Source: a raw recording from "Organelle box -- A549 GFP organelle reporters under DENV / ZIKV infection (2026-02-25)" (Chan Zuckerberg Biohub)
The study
Live human lung adenocarcinoma cells (A549), each well carrying one GFP-tagged organelle marker, were imaged in 3D every 6 h on a spinning-disk confocal in two uninfected wells, one Dengue-infected well and one Zika-infected well. Filming began a few hours after virus was added to the infected wells; no dose is given.

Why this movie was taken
It is one uninfected control field, from well B1, of 36 fields filmed with this marker (18 uninfected, 9 Dengue, 9 Zika), for comparison with the infected fields. It was not chosen for what it shows. Left: GFP-tagged EDC4, a marker for P-bodies, as a maximum projection that may not span the cells' whole depth, reduced in size, gamma 0.7; the brightest parts can saturate. Right: label-free phase of the same field, one plane. 0.352 µm per pixel. Only four frames, at 0, 6, 12 and 18 h after the first; cells can move, divide or detach unseen between them. Contrast is fixed; bleaching, drift and focus are not corrected. Fields of one well may overlap.

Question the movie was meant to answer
Without virus, how do the EDC4 signal, its distribution within cells, and the cells' number, shape and arrangement compare across the four time points?

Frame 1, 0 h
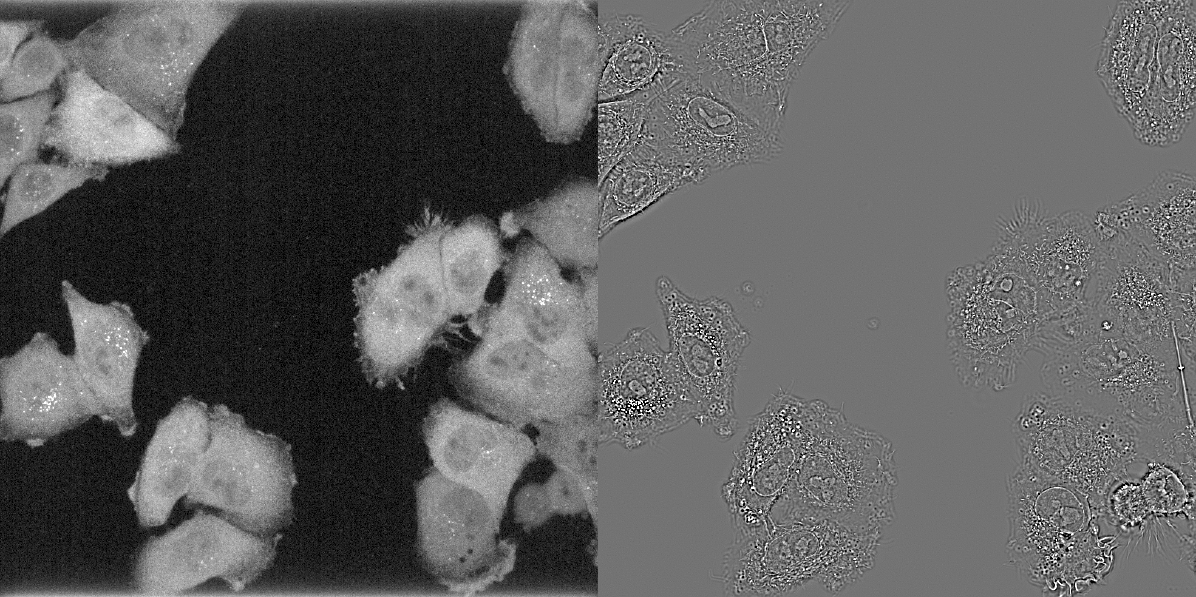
These A549 lung carcinoma cells carry GFP on EDC4, a scaffold that helps hold the decapping enzyme DCP2 and its activator DCP1 together. In other work, EDC4 exchanges between the cytosol and P-bodies, membraneless condensates of decay factors and mRNAs withdrawn from translation, so their number and size shift with mRNA supply, translation, stress and cell cycle. Flaviviruses can disturb P-bodies [PMC6513825]; this uninfected field shows how much they vary without virus.

At the start, most EDC4 is dispersed through the cytosol. Nuclei are somewhat dimmer and nucleoli darker still, as expected for a mainly cytoplasmic protein. Only a minority sits in bright puncta, and neighbours differ sharply: both cells of the left-hand pair and one cell of the right-hand island have dozens packed beside the nucleus, while others have a few or almost none. The puncta are probably P-bodies, though such tight juxtanuclear clusters could include autofluorescent lysosomes, since phase shows many granules there.

About two dozen cells, some cut by the field edge, form small, spread islands with much free substrate. Some free edges bear fine, spiky protrusions, either filopodia or retraction fibres; one frame cannot tell which. Near the lower right, two small, rounded, refractile cells touch, perhaps recent daughters or poorly attached cells. Most others look flat and healthy, with room to migrate and divide.

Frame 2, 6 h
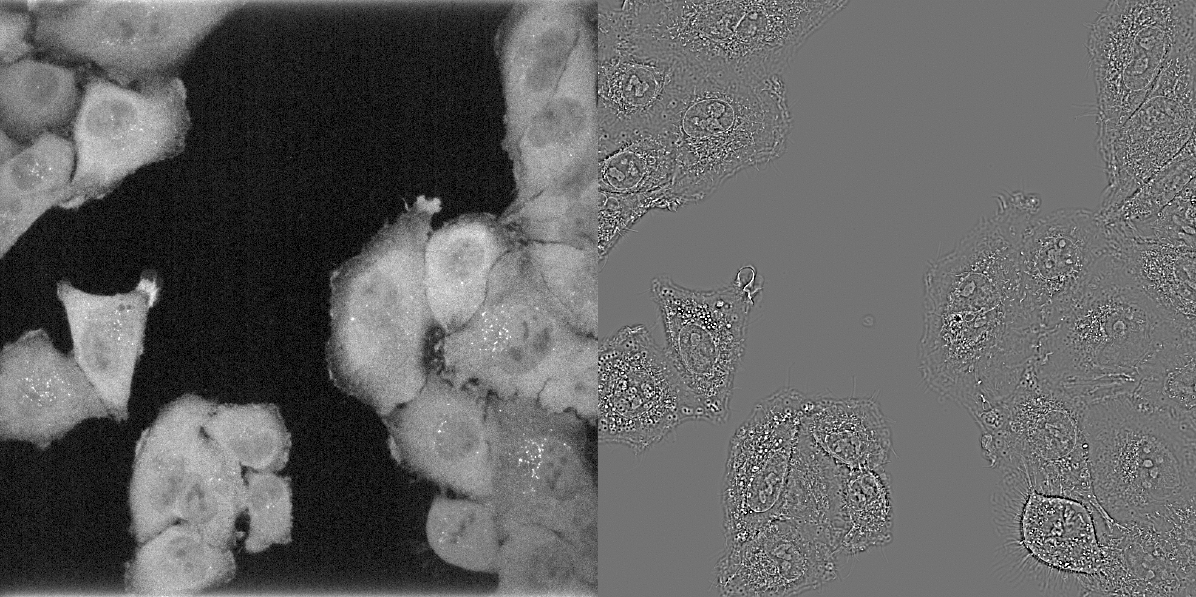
The cells have spread and joined up while most EDC4 stays dispersed in the cytosol. On the right, separate groups now form a nearly continuous sheet, with most gaps closed to thin seams. The large cell on its free edge has pushed out a broad, thin lamella where spikes stood before, probably driven by actin assembly. In the left-hand pair, the upper cell has instead narrowed and carries a ruffled tip.

The lower-middle island has gone from three cells to five. Its two small neighbours are probably daughters of one division, but that explains only one extra cell, so another division or an arrival from outside the field is needed. Near the lower right, a compact, refractile cell with fine retraction fibres is probably in mitosis: a dark bar about 13 µm long excludes EDC4, and phase shows condensed, rod-like bodies there and no nuclear outline, as for a metaphase plate. It keeps a few puncta. P-bodies mostly dissolve near nuclear envelope breakdown in other cells [PMC3534667], so these may be remnants or other granules.

Puncta remain cell-specific. The strongly punctate right-hand cell probably keeps a looser juxtanuclear cluster, and another punctate cell lies below it. The left-hand pair has faded, most clearly its upper cell, whose brightest puncta fall from about thirteen to four while its cytosolic EDC4 does not drop. Across the field the number of brightest puncta barely changes.

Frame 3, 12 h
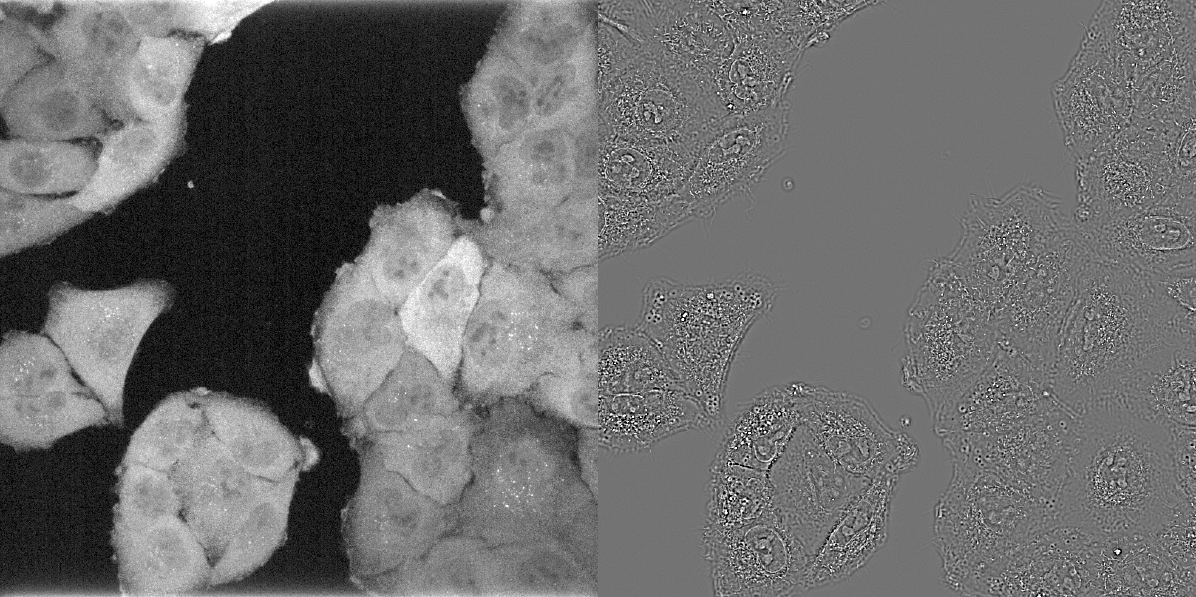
The cells are packing together and probably multiplying, while EDC4 stays mostly cytosolic. The lower-middle island has closed its inner gaps into a smooth-edged cluster of about six cells, up from about five, as expected when cell-cell adhesions hold growing neighbours together. Its granule-rich left cell seems to have become two, parted by a straight seam. The suspected mitotic cell is no longer rounded, and flat cells fill its area. That fits a completed division, but the daughters cannot be assigned. A seam between two nuclei suggests the lower cell of the left-hand pair divided too.

The upper cell of that pair has lost its ruffled tip and respread with a thin lamella. On the right-hand sheet's free edge, two cells sit where one broad cell lay, through either division or rearrangement. The strongly EDC4-bright cell wedged behind them is probably the oval neighbour that was already brighter than most at 6 h.

The brightest puncta have roughly halved across the field, in both strongly punctate right-hand cells and in the left-hand pair. Cytosolic EDC4 has not fallen and the remaining puncta are as sharp as before, so bleaching of the GFP pool or lost focus explains this poorly. P-bodies may have partly dispersed into the cytosol, though puncta outside the projected depth or fading autofluorescent granules remain possible.

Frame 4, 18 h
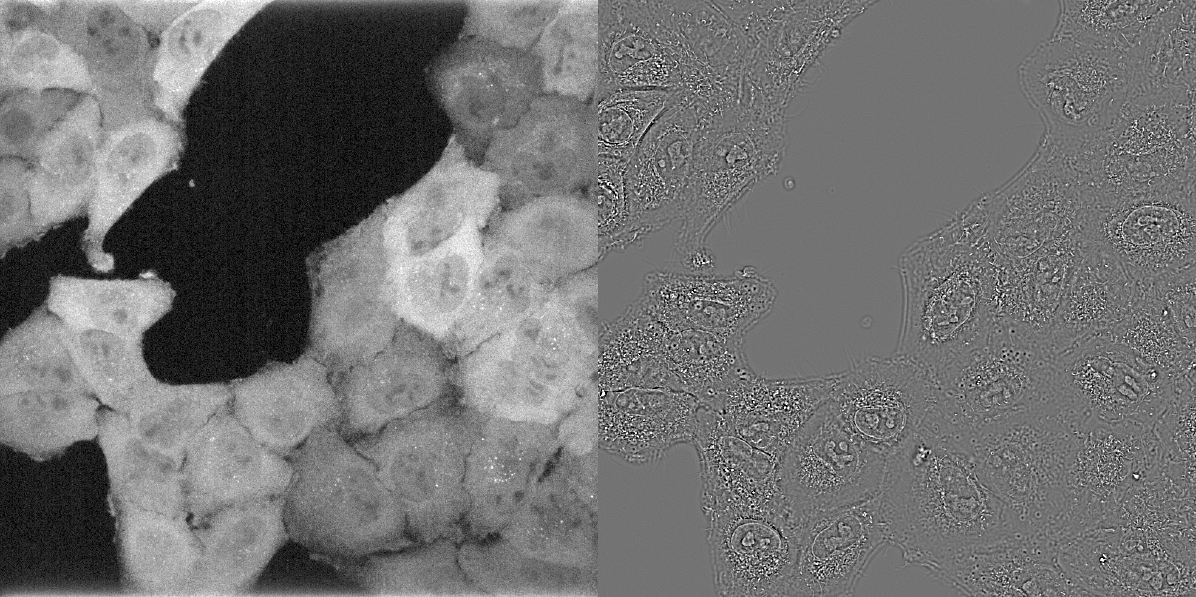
Most of the separate islands have merged by spreading and migrating into contact, and some cells have probably divided. The lower-middle group loosens from a compact cluster and joins both the left-hand cells and the right-hand sheet, making one continuous sheet along the lower side of the main open space. Its cell number stays near six, so here rearrangement explains more of the gap closure than division. The upper-left group is still separate. One of its cells carries a narrow, round-tipped process about 20 µm long that stops about 2 µm short of the left-hand cells. Its tip lies on substrate that was bare at 12 h, so the cell has reached outward during the interval, though it may have pulled partly back since.

Two neighbouring EDC4-bright cells now sit where one was wedged at 12 h. They are probably daughters that inherited its high expression, though an unseen neighbour exchange is possible. The former upper cell of the left-hand pair also seems to have become two.

EDC4 remains mostly cytosolic, and a few right-hand cells keep clustered puncta, so P-bodies are not lost altogether. But the brightest puncta have become rarer across the field, about 15 against 44 at the start although the cells now cover much more area, while cytosolic EDC4 is undiminished. Without virus, then, puncta stay cell-specific but decline as the hours pass.

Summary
EDC4 is a scaffold of the mRNA decapping machinery that, in other work, exchanges between the cytosol and P-bodies. In these A549 cells most EDC4 stays in the cytosol from 0 to 18 h, dimmer in nuclei and darkest over nucleoli, while a minority of cells carry distinct puncta, whose brightest members become rarer.

At 0 h, about two dozen cells form loose islands, some with spiky edges. By 6 h they spread and adhere to neighbours, and the right-hand groups form a nearly continuous sheet. One compact cell is probably in mitosis, with a plate-like dark bar that excludes EDC4. By 12 h the lower-middle island has closed into a smooth-edged cluster, and the brightest puncta have roughly halved in number. By 18 h spreading and migration have joined the lower-middle group to both the left-hand cells and the right-hand sheet; the upper-left group stays just apart. Division probably adds cells throughout, but every lineage crosses six unseen hours.

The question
Arrangement is clearest: cells cover about 43, 52, 62 and 71% of the field at the four times, and separate islands become a largely joined sheet around open space. Visible cells rise from about two dozen to more than thirty, through probable division and possibly entry from outside the field. Cells stay mostly flat, but crowding makes them more closely fitted and polygonal.

EDC4 remains mainly cytosolic in all four frames, with strong differences between cells, and the cytosolic level does not fall. Puncta persist at 18 h, but the brightest drop from 44 to 40, 21 and 15 while cell area grows. Per unit cell area that is a fall of about 85%, and three other uninfected fields from two wells fall by 85 to 96%. Steady cytosolic signal and equally sharp puncta argue against bleaching of GFP or defocus. Whether the puncta are all P-bodies, and whether the projection misses some, stays open. Infected fields must therefore be compared with controls at the same hour.

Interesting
1. One EDC4-bright cell at 12 h, probably a cell already brighter than most at 6 h, is replaced by two bright neighbours at 18 h. Daughters may inherit high expression, although a thicker cell body could also raise the projected signal. Confidence is moderate. Imaging every ten minutes with a nuclear marker and a volume reference would test this.

2. The brightest juxtanuclear puncta decline without virus. Crowding alone is a poor explanation, because in one uninfected field of the other well they fell by more than half in the first 6 h while cell cover hardly changed (31 to 32%). Cells might instead be recovering from handling or changing mRNA supply, or some puncta might be autofluorescent lysosomes that fade under illumination; a few puncta also persist in the mitotic cell, when P-bodies usually dissolve [PMC3534667]. The decline is well supported, its cause a guess. Film fields first exposed at different hours, co-stain DDX6 and LAMP1, image untagged cells, and add cycloheximide, which disperses P-bodies in other work.

3. At 18 h an upper-left cell's narrow, round-tipped process stops about 2 µm from the left-hand cells, on substrate that was bare at 12 h. It could be an exploratory protrusion that helps bridge islands, or one already retracting. The process is clear, but its function is a guess. Fast imaging with actin and E-cadherin markers would show its direction of growth and whether it forms a junction.

